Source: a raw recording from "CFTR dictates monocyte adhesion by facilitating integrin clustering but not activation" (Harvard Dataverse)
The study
The authors ask how the chloride channel CFTR, which is mutated in cystic fibrosis, affects monocyte adhesion through integrins. In this assay, monocytes are filmed in a flow chamber with or without the chemokine CCL2 and with 0, 10 or 50 µM CFTR inhibitor, on three experiment days.

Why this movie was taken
It is one of many fields recorded to compare monocyte behaviour under flow between conditions. This one has CCL2 and no inhibitor; no addition during the movie is recorded. The paper describes a chamber coated with P-selectin and ICAM-1. The monocytes' source is not recorded for this assay (human blood monocytes elsewhere in the study). Single-panel transmitted light with DIC-like relief, no fluorescence; integrins are not labelled. Dark bands at top and bottom appear to be the channel walls. Flow runs right to left (inferred). 30 raw frames, 0.1 s apart (rate inferred), 0 to 2.9 s; about 0.97 µm per pixel (inferred), no registration or shading correction. Shear stress and time since perfusion began are unknown, and cell density differs between fields. 'Adherence' names the assay, not each cell's behaviour. The movie may be uneventful.

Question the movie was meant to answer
With CCL2 and no CFTR inhibitor, how do the monocytes in this field behave under flow over about 3 s, and do they all behave alike?

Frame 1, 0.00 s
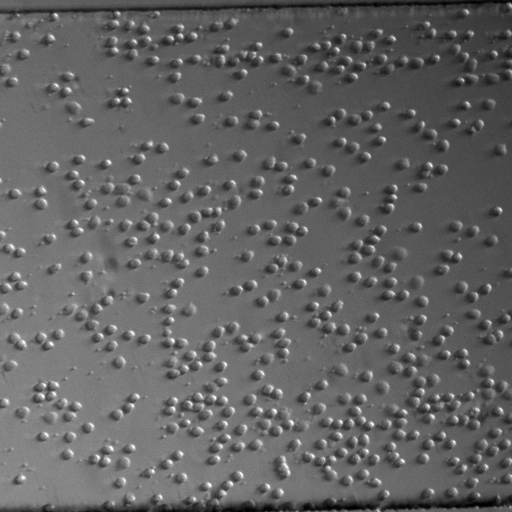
These monocytes are being filmed as they meet a mimic of inflamed endothelium: a channel floor described as coated with P-selectin and ICAM-1. In leukocytes generally, PSGL-1 forms brief, force-bearing bonds with P-selectin, so a captured cell rolls as bonds break at its rear and form at its front. CCL2, acting through CCR2, can then signal inside the cell to extend and activate the β2 integrins LFA-1 and Mac-1, whose binding to ICAM-1 turns rolling into arrest within seconds or less. The study asks whether CFTR influences that integrin step; this field, with CCL2 and no inhibitor, is a reference state.

Several hundred monocytes already occupy the field, so accumulation began before filming. Most are compact and round with crisp relief, consistent with cells at the floor that have not spread widely or polarised. A minority look broader and fainter; they may be flatter, or simply sit at another focal height. Many cells lie in pairs, short rows and clumps, perhaps because bound cells help capture others, as leukocytes do through L-selectin and PSGL-1, though crowding could also produce this. A single frame cannot separate firmly arrested cells from slow rollers; displacement along the flow over the next 3 s will.

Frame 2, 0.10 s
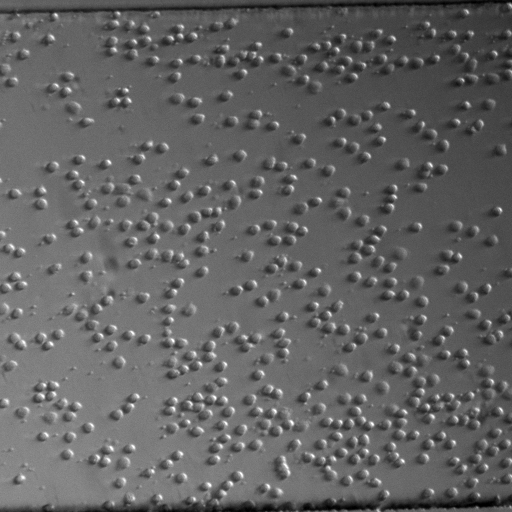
Bonds to the floor hold nearly all the monocytes over this 0.1 s: isolated cells, pairs and clumps keep their positions and spacing, and none visibly detaches or spreads. At least two already yield. One beside a side wall, midway along the field, and one near the opposite wall, touching a broad neighbour, each advance about 1–2 µm downstream, or 10–20 µm/s; a third, also near the opposite wall, shifts slightly less.

Shear stress is unknown here, but in comparable flow chambers an unbound leukocyte near the floor typically travels tens of micrometres in this time. The movers are therefore probably rolling on P-selectin bonds, and the still cells are probably bonded too. That does not yet show integrin arrest: rolling at a few micrometres per second would be invisible over one interval, and a roller can also pause on a few bonds.

The broader, fainter cells also stay put, which argues against them being freely carried overhead and leaves flattening or a different focal height open.

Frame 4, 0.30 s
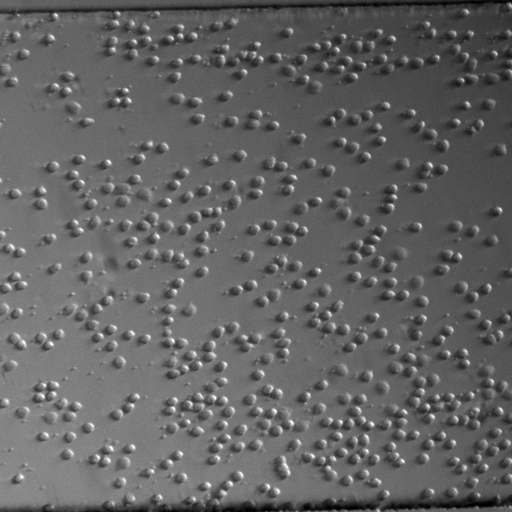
Bonds to the floor continue to hold almost every monocyte: over this further 0.2 s, isolated cells, rows and clumps keep the same spacing, and none visibly detaches, arrives or spreads. Staying put for 0.3 s in total makes fast rolling unlikely for most of them, but micrometre-per-second creep would still be at the limit of detection.

The early mover beside the side wall advances another 2 µm or so and comes up against a fixed neighbour, and those near the opposite wall each gain about 1 µm. One isolated monocyte near the downstream edge, close to the first side wall, joins them. It shifts about 1–1.5 µm downstream while its neighbours stay in place, roughly 5–7 µm/s. That would suit selectin-supported rolling, with too few active β2 integrins engaged to stop it, though a cell tugging on its tethers could move as far, and only continued movement in the same direction would separate these. CCL2 and ICAM-1 alone cannot show that the stationary majority is integrin-arrested.

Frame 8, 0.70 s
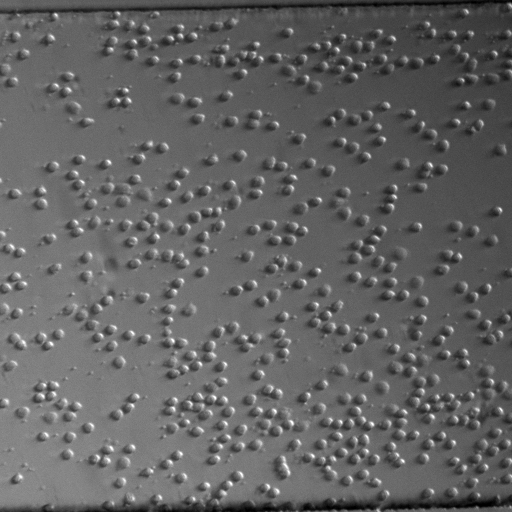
Bonds to the floor hold nearly all the monocytes through 0.7 s, but several keep yielding to the flow, so the population is probably not uniform. The isolated monocyte near the downstream edge creeps about another 1 µm in the same direction, strengthening the case for slow rolling. Another, low in the field but farther from that edge, shifts its body downstream by roughly 1 µm while a speck beside it and the neighbouring cells stay put. Near the opposite wall, the cell touching a broad neighbour advances about 2 µm along it, near 5 µm/s. By contrast, the side-wall mover that met a fixed neighbour nearly stalls, so cell contact can apparently hold a weakly bonded monocyte.

A few micrometres per second is a pace P-selectin bonds could set by breaking and reforming under load. For the cell with the speck, the body may instead be pivoting or deforming over a fixed contact, since the step is still small.

The remaining cells neither detach nor visibly spread. Their longer hold fits integrin–ICAM-1 arrest but could still include very slow rollers.

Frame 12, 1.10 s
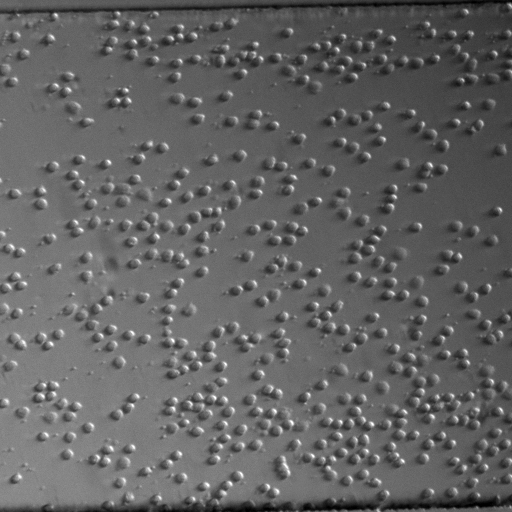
Uneven bonding to the floor is becoming clearer: nearly every monocyte holds its place through 1.10 s, while the cell with the adjacent speck keeps yielding to the flow. Its body advances about another 2 µm downstream, roughly 5 µm/s, and a gap opens between it and the speck on its upstream side, which barely moves. Repeated steps in one direction fit slow rolling on P-selectin, though deformation over a partly anchored contact remains possible. The mover near the opposite wall also gains about 2 µm as it passes its broad neighbour, and the cell near the downstream edge creeps about 1 µm, so its advance has slowed rather than stopped.

Another monocyte, by the side wall in the downstream half, shifts about 1 µm and changes its surface relief and lower outline. It may be turning or reshaping while attached, but its path is too short to call it rolling. Farther upstream along this wall, the cell that met a fixed neighbour stays stalled.

The majority neither detaches nor visibly spreads. Holding for over a second strengthens the case for arrest, probably through integrin–ICAM-1 bonds, though tight P-selectin tethering is not excluded.

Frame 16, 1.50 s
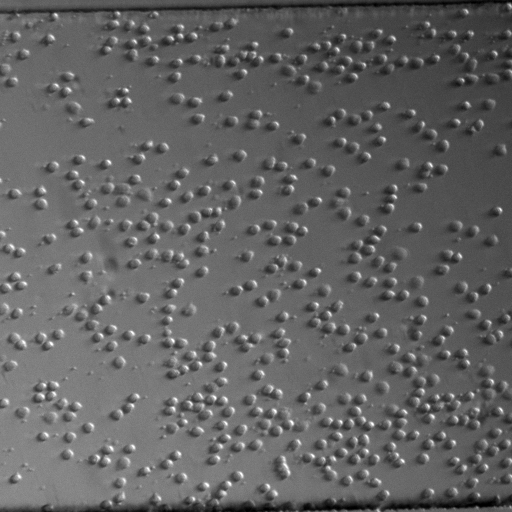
Bonds give way abruptly under the side-wall cell whose outline was changing: it travels about 8 µm downstream in some 0.2 s, near 40 µm/s, then stops beside the next monocyte along the wall. That neighbour starts to shift at the same time and is displaced about 2 µm, so the slip was probably braked by contact as well as by fresh bonds. In neutrophils, breakage of one load-bearing tether produces a comparable forward jump [PMC4928115]. The stopped cell is left tapered, perhaps strained over remaining attachments, and the next cell upstream along the wall becomes tapered too.

Near the opposite wall, a particle much smaller than a monocyte leaves one cell's downstream surface, is carried about 80 µm at near 400 µm/s, and catches on another monocyte. It gives a direct reading of flow, roughly ten times faster than the slip, and confirms its direction.

In a nearby crowd, a compact monocyte creeps about 2 µm toward a broader, stationary neighbour. Farther upstream by the wall, the stalled cell begins to slide round the neighbour that held it. The majority stays put despite shared CCL2 exposure, possibly through unequal integrin activation or bond number.

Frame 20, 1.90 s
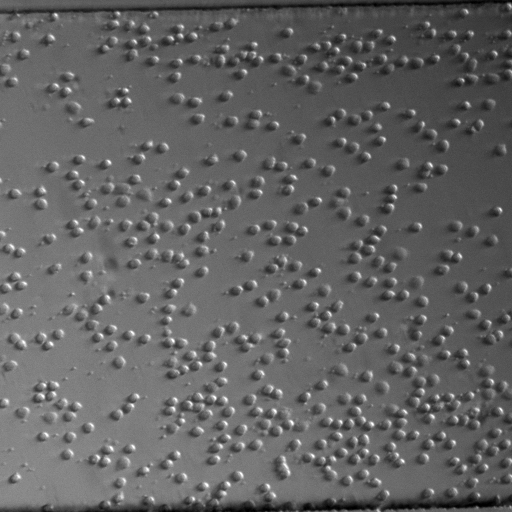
Bonds give way under a second side-wall monocyte, the tapered one upstream of the cell that slipped before. It travels about 7 µm in some 0.2 s, near 35 µm/s, then stops, and its tapered upper outline rounds up as it goes, as if a strained attachment let go or the cell turned. The first slipper only creeps, by 1–2 µm, together with the neighbour it stopped against. The two cells thus make separate slips, each quickly caught, rather than one steady roll; P-selectin bonds failing and reforming could do this.

The compact monocyte in the nearby crowd also keeps moving, about 2–3 µm, passing along its broad, stationary neighbour, which seems to deflect rather than stop it. Farther upstream by the wall, another cell slides 2–3 µm round its fixed neighbour in the same way. The slow mover with the adjacent speck advances only about 1 µm, while the speck now shifts 2–3 µm, perhaps because a thin tether links them. The cell near the downstream edge creeps less than 1 µm; the one near the opposite wall gains about 3 µm.

Nearly all other monocytes remain held without visible detachment or spreading, so arrest still probably dominates, with a few cells poorly secured.

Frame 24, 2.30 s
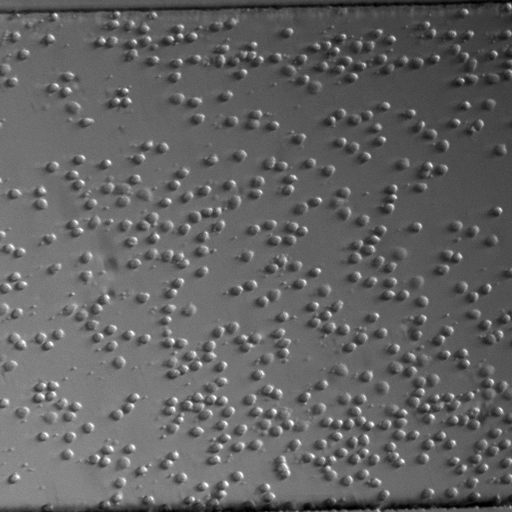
Bonds now hold both side-wall slippers: the upstream one stops and the other creeps only 1–2 µm with its neighbour. Extra P-selectin tethers, newly engaged integrins or the contact itself could brake them; one slow interval cannot show arrest, since rolling is naturally jerky. The fastest cell is now the one near the opposite wall. It swings about 8 µm around its broad neighbour, mostly across the flow, and ends on that cell's downstream side. Drag alone would not carry it sideways so far, so it probably pivots on the neighbour while its own floor bonds let go.

Flow itself shows along the other side wall. A few faint blurred objects sweep by at about 2 mm/s, and a small particle leaves a monocyte's downstream surface and is carried at some 330 µm/s. Held cells therefore resist a stream far faster than any slip seen here.

The slow mover and its speck shift downstream together by 1.5–2 µm, strengthening the idea of a link. The compact monocyte keeps passing its broad neighbour. In a nearby pair, one monocyte that had been creeping slowly gains another 2 µm and a pointed outline, while its partner stays fixed. Nearly all other cells stay held.

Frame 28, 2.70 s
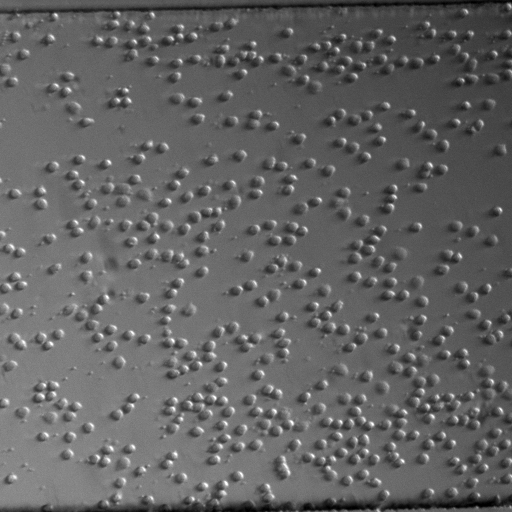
Bonds to the floor still let a few monocytes slip slowly, and no cell repeats a fast run. Both side-wall slippers move less than 1 µm in 0.4 s, so their braking has persisted through a second interval, which weakens the idea of a brief pause. The small particle carried along this wall arrives at a pair of touching monocytes at about 2.5 s, sticks, and is drawn into the cleft between them by 2.7 s. Its nature is unknown; a platelet is possible, since platelet P-selectin binds monocyte PSGL-1 [PMC13229373].

The slow mover and its speck travel about 1–1.5 µm together, as linked objects would. In the nearby pair, the pointed monocyte shifts another 1 µm, and its point faces across the flow and moves with the body, which fits turning against its fixed partner better than strain on an upstream tether. The first suspected roller, near the downstream edge, moves 3 µm or so, now fitting intermittent rolling better than a tug on fixed tethers. Near the opposite wall, the cell that swung round its neighbour gains about 3 µm, and another beside the wall slips 2–3 µm.

Nearly all others stay put without visible spreading, making integrin–ICAM-1 arrest likely for many, though unproven. Bond number, integrin activation or time since landing may differ between cells.

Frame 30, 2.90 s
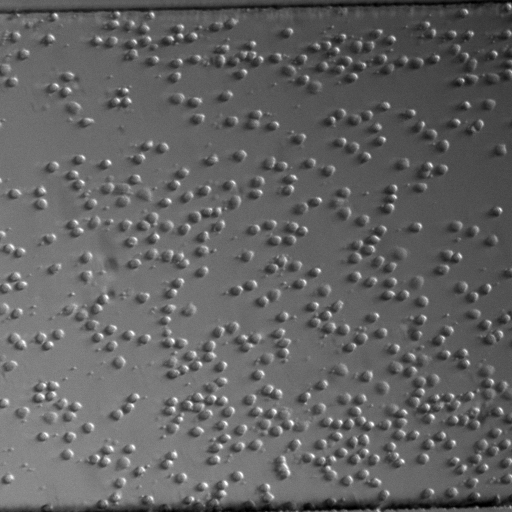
Bonds release the first suspected roller, near the downstream edge, in its fastest stretch: it travels about 3 µm downstream in 0.2 s, most of it in the last 0.1 s, while nearby cells hold. After creeping at an uneven pace for nearly 3 s, this supports intermittent rolling, probably as a few load-bearing P-selectin bonds fail before new ones catch the cell.

The side-wall monocytes stay braked, shifting about 1 µm at most. The slow mover's body and its speck each advance 1 µm or less, too little to test the link between them. The compact monocyte beside its broad neighbour shows no clear advance.

Nearly all the others have held throughout without visible detachment or spreading. About 95% have shifted less than 1 µm in 2.9 s, which excludes steady rolling even at half a micrometre per second for them, though not a long pause on selectin bonds. Despite CCL2 and no added CFTR inhibitor, the monocytes do not behave alike: most adhere stably, probably through β2 integrin–ICAM-1 bonds, while a few roll or slip jerkily. With neither integrins nor CFTR activity measured, this field alone cannot say what separates them.

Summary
Monocytes are captured when PSGL-1 binds P-selectin, and CCL2 signalling can then activate β2 integrins that grip ICAM-1 and stop the cell. This is known biology; the movie shows only cell motion. From 0.00 to 2.90 s nearly all of several hundred monocytes stay bound without visible spreading or detachment; about 95% shift less than 1 µm.

About fifteen slip downstream. One creeps about 9 µm, and its upstream speck starts following only after about 1.5 s. The cell near the downstream edge moves about 11 µm, fastest at 2.70–2.90 s. Two side-wall cells make separate slips: one runs about 8 µm at 1.1–1.3 s and stops against a neighbour, which shifts; the next runs about 7 µm at 1.6–1.8 s. Near the opposite wall, one cell covers the greatest distance, about 16 µm downstream, swinging round a fixed neighbour near 2.1 s. No new monocyte is seen to land and stay.

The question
The monocytes do not all behave alike. With CCL2 and no inhibitor, most hold still throughout (compare 0.00 with 2.90 s), while about 3% creep, roll or slip by more than 2 µm, nearly all in the same direction. Small particles carried the same way at 300–400 µm/s confirm the flow. The clearest evidence is the side-wall cells (1.10, 1.30, 1.60 and 1.80 s), the downstream-edge cell (2.30 to 2.90 s) and the opposite-wall cell (1.90 and 2.30 s).

The movie shows clearly that behaviour is mixed, but only partly what the behaviours are. Steady rolling is excluded for the still majority, but a long selectin-bound pause is not, and bonds are not labelled. Nor does this field stand for its condition: in two other fields of the same day, one with CCL2 and one without, about 60% of cells moved more than 2 µm in the same time. This stillness therefore cannot be credited to CCL2 alone; local flow, coating, crowding and time since landing may differ. No inhibitor field was compared, so CFTR's part is not addressed.

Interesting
1. Small particles leave the downstream surface of one monocyte, are carried about 80–100 µm, and stick to another (1.2–1.5 s near one wall; 2.1–2.5 s near the other, then drawn into a cleft between two cells). They may be platelets or cell fragments handed on through P-selectin and PSGL-1. Confidence in the motion is high, in identity low. A platelet marker and P-selectin block would test it.

2. Movers cluster beside one side wall, about 11 of 83 objects there against 3 of 356 in mid-channel; the strip by the other wall has 3 of 87. Thinner coating, altered flow or recent landing may explain it. Confidence is good for the pattern in this field, low for the cause. Map the coating with antibodies, measure local flow and repeat across fields.

3. Several movers are halted or steered by neighbours: cells slide or swing round fixed ones, and one slip ends against a cell that then moves. Cell–cell bonds or simple obstruction could do this. Confidence in the contact is good, in bonding low. Blocking L-selectin or PSGL-1, and comparing sparse with crowded fields, would separate them.

